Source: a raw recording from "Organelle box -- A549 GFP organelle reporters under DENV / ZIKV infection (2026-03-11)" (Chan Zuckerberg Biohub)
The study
Live A549 human lung adenocarcinoma cells, each well carrying one GFP-tagged organelle marker (MAP1LC3B, LAMP1, PNPLA2, RPL36, EDC4 or GOLGA2), were imaged in 3D every 6 h on a spinning-disk confocal, in two uninfected replicate wells, a dengue-infected well and a Zika-infected well.

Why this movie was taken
It is one field of many in a systematic collection, not chosen for what it shows, and may be uneventful. It comes from the dengue well C4, one of 9 fields there; fields of one well may overlap and are not independent replicates. Left panel: GFP-tagged RPL36, a ribosome marker, as a maximum projection that may not span the whole cell depth (gamma 0.7, fixed contrast, brightest parts can saturate). Right panel: the same field in label-free phase, one plane. 0.353 µm per pixel. Only 4 frames, at 0, 6, 12 and 18 h after the first; filming began a few hours after virus was added, dose not given. No channel reports which cells are infected. Cells can move, divide or detach unseen between frames. Bleaching, drift and focus are not corrected. Companion movies with the same marker show uninfected (A4, B4) and Zika (D4) wells.

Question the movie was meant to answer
Do the distribution or level of the RPL36 signal, and the cells' shape and number, change over 18 h in a dengue-infected well, and if so how?

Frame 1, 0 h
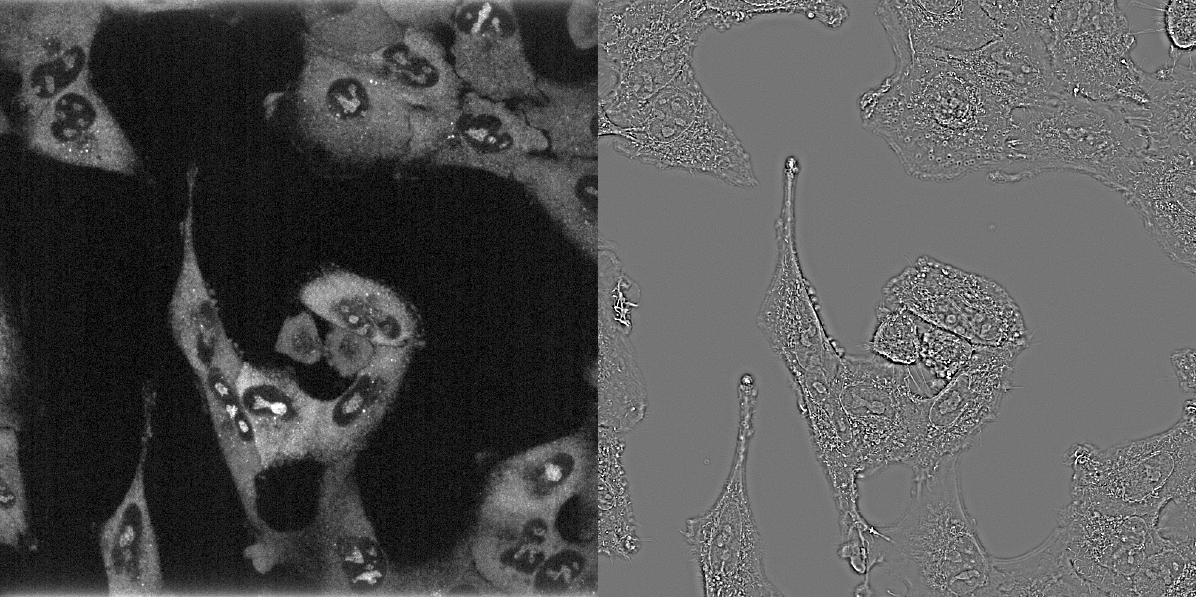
These A549 lung carcinoma cells are building and using ribosomes, and GFP-tagged RPL36, a protein of the large (60S) subunit, marks both ends of that process. From other work, RPL36 is made in the cytoplasm, imported into the nucleus and assembled with ribosomal RNA in the nucleolus, and the subunits are then exported to translate mRNA. The frame fits this cycle: most nuclei hold distinct, often lobed nucleoli in dark nucleoplasm, surrounded by a fairly even cytoplasmic signal from mature subunits and perhaps some free tagged protein. Nucleolar enrichment varies between cells: some nucleoli far outshine the cytoplasm, while those of the left-hand cells are no brighter than it.

Dengue virus has a positive-strand RNA genome that host ribosomes must translate, largely at the ER. The experiment asks whether infection alters ribosome distribution or amount, or cell shape and survival. No channel identifies infected cells, so differences in brightness between neighbours cannot be read as infection.

At this early stage the culture looks largely healthy: flat, spread cells form islands with open space between them, and two spindle shapes, the upper one holding two nuclei, extend long, thin processes, probably trailing tails or protrusions of motile cells. A rounded cell with even RPL36 and retraction fibres, cut by the field's edge, may be in mitosis. Two small, compact cells within the central cluster have only weak nucleolar signal. They may be recent daughters rebuilding nucleoli after mitosis, although stress or a different focal height could look similar.

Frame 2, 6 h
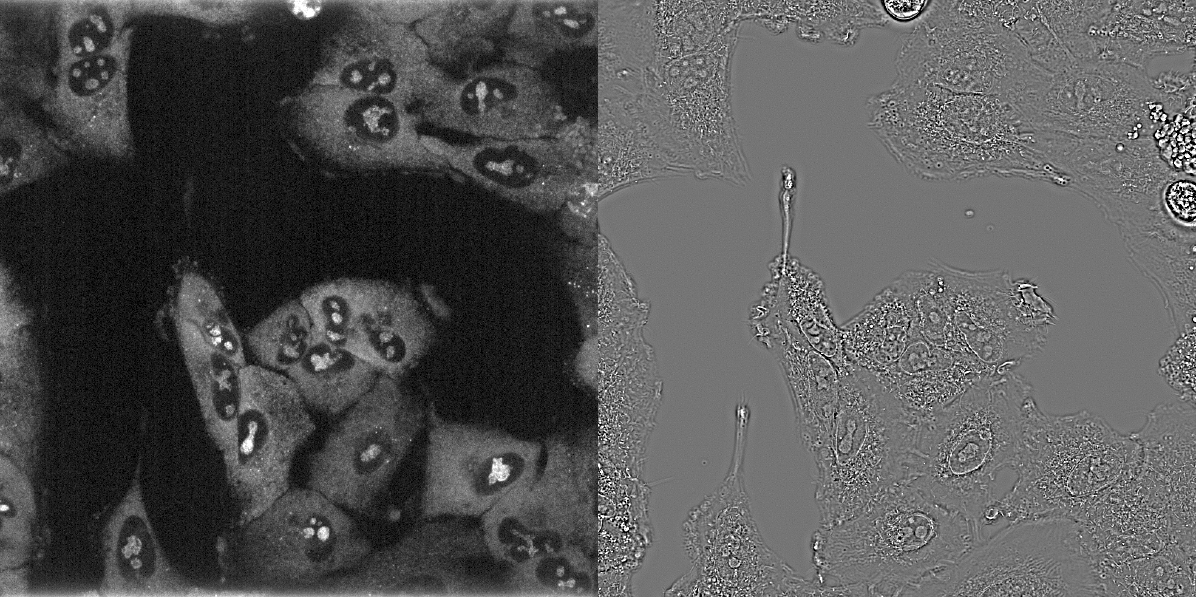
The cells keep making ribosomes while spreading and rearranging: RPL36 still fills nucleoli in nearly every nucleus, with no nucleolar breakup or new cytoplasmic clustering. In the central island, the two compact cells with weak nucleoli are gone, and flat, tightly joined cells with distinct nucleoli occupy their place. This supports the recent-daughter reading, since nucleoli re-form as rRNA transcription resumes after mitosis, though identities cannot be traced across 6 h. The inner island cytoplasm has dimmed by about a third, whereas the adjoining spindle pair has hardly changed, so thinning by spreading explains it better than bleaching, which should affect both.

Cells have also closed the gap within the island. Cytoplasm has been drawn out of both long processes, leaving thin stalks with little RPL36, but their ends differ: the upper tip has shifted by only about 5 µm, while the lower has withdrawn about 11 µm toward its cell. The lower process therefore behaves like a tail being retracted, and the upper one like a tail still firmly stuck at its end.

At the field's edges, further round cells and a cluster of bleb-like bodies appear; the cluster suggests a dying cell, while rounding alone could be mitosis. Neither can be attributed to dengue.

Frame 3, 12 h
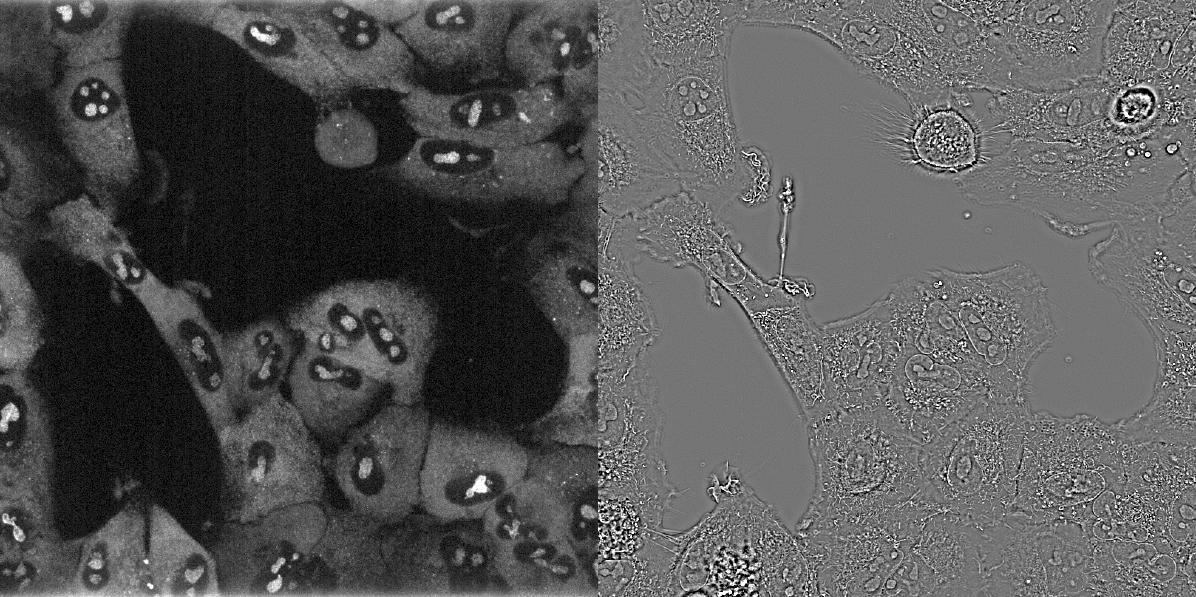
The cells keep dividing and closing gaps while their ribosome production looks intact. At the edge of the upper sheet, one cell about 21 µm across has rounded up, its RPL36 spread evenly with no visible nucleolus and retraction fibres anchoring it all around. This fits mitosis, when rRNA transcription stops and nucleoli disassemble, although detachment or early death cannot be excluded. Where the lower spindle cell stood, its stalk is gone and two cells lie side by side along a straight border, each with nucleoli, so it probably divided between frames. Death continues at a low level: a refractile round cell with small bodies lies over an intact cell at the upper right, and two coarse granular clusters over the lower left cells may be dead-cell fragments, though vesicle-filled cytoplasm could look similar.

The pair that formed the upper spindle has stretched to the left-hand sheet and now bridges the gap, drawn out along a smooth, concave edge that suggests tension. Its old stalk, nearly empty of RPL36, still runs from the pair's margin to a tip that has moved only about 3 µm more, so the attachment has outlasted the cells' change of direction.

RPL36 keeps its overall pattern, but enrichment can rise: in the left-hand cell with five round nucleoli, they have gone from about equal to the cytoplasm to over twice as bright. Infected cells remain unidentified, so nothing here can be credited to dengue.

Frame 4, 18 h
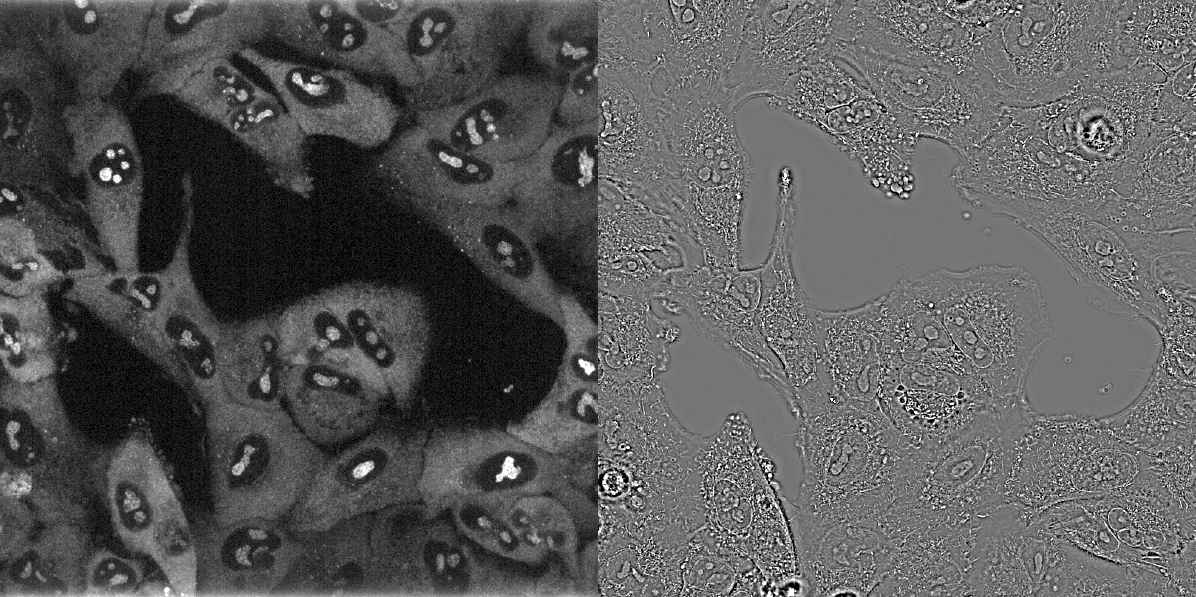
The cells keep closing the open space while ribosome production continues. The rounded cell at the upper sheet's edge is gone; nearby, two nuclei lie side by side, each with several small nucleoli, above a blebbed margin. This supports mitosis at 12 h, since new nucleoli form as many small bodies before fusing, but identities are untraced and one binucleate cell is possible.

The left-hand cell with five round nucleoli keeps their arrangement, so it can be followed: it has elongated and its nucleus has moved about 25 µm as the cell advanced to touch the bridging cells. Its nucleoli have brightened again, to about three times the cytoplasm, while the cytoplasm has barely changed. More nucleolar RPL36 could mean faster subunit assembly, slower export or more tagged protein; the image cannot tell which. One bridging cell now sends RPL36-containing cytoplasm along the old stalk to its tip, so the stalk still works as a track for the cell's protrusion.

One island cell now has phase-dense vesicles packed beside its nucleus, matched by small RPL36-free holes. They could be lipid droplets or vacuoles, perhaps from stress, but its nucleolus looks normal. Similar vesicles fill a cell in an uninfected well, so they are not evidence of infection. Over 18 h RPL36 keeps its nucleolar and cytoplasmic pattern; dengue effects remain unresolved without infected-cell identification.

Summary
Ribosomes are built in nucleoli and work in the cytoplasm, and GFP-RPL36 marks both sites. That pattern held for 18 h: in most interphase cells RPL36 stayed in distinct nucleoli, low in nucleoplasm and fairly even in cytoplasm. Localization suggests continuing ribosome assembly but does not measure its rate or translation.

The culture filled in, from about 58% of the field covered to 88%. At 0 h, islands and spindle shapes stood apart; by 6 h the central island had spread and closed its inner gap. At 12 h, the upper spindle pair bridged to the left-hand sheet, and a rounded cell with even RPL36 and no visible nucleolus fitted mitosis. By 18 h it was gone, with two adjacent nuclei nearby. I count about 22 nuclei at 0 h and 40 at 18 h, including those cut by the edge, from division and probably cells moving in. One rounded cell was present at 0 h; round or blebbing cells and granular clusters appeared from 6 h, but there was no widespread death.

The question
Partly. Cell number and shape clearly changed: cells spread, joined and became more numerous. Three uninfected fields filled in similarly (50–74% to 84–100%), so dengue did not visibly prevent this. RPL36 kept its distribution, but its balance shifted somewhat: typical cell signal fell about 13% (3–12% in the uninfected fields), while nucleoli tended to brighten relative to cytoplasm. A rough sampling shows the same trend in the uninfected fields, so spreading, density or time in culture explains it as well as infection. The wells show no dengue-specific RPL36 change, but a small effect, or one in a few cells, would be missed: infected cells are unidentified and infection may be sparse or early. In other work dengue strips ribosomes from host mRNAs, measurably by 18 h after infection in Huh7 cells, with similar repression in A549 (PMC5225315); a ribosome marker need not reveal this. Infection staining in all wells is needed.

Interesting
1. The upper spindle's process kept its tip within about 8 µm for 18 h, thinned to a stalk by 6 h, and again held RPL36-containing cytoplasm at 18 h, whereas the lower process withdrew 11 µm by 6 h and was gone by 12 h. The upper one may be a lasting adhesion that guides or anchors cells. Its persistence is clear, re-use moderately so. Minute-scale imaging with paxillin and membrane labels, then cutting the stalk, would test this.

2. One island cell had phase-dense vesicles beside its nucleus at 18 h, matched by RPL36-free holes and not evident there at 12 h. They could be lipid droplets or vacuoles. Dengue raised lipid droplet number about threefold in BHK cells at 48 h (PMC2760139), but an uninfected cell here carried many similar vesicles, so a dengue link is only a guess. BODIPY, LysoTracker and dengue NS3 or envelope staining would separate these.

3. A left-hand nucleus shows five round nucleoli in much the same arrangement in all four frames, while their RPL36 rose from about 0.8 to over 3 times the cytoplasm. I am fairly confident it is one cell from 12 to 18 h, and think it likely from 0 h. Frequent imaging with a nuclear label and an rRNA synthesis assay would show whether ribosome production rises with it.

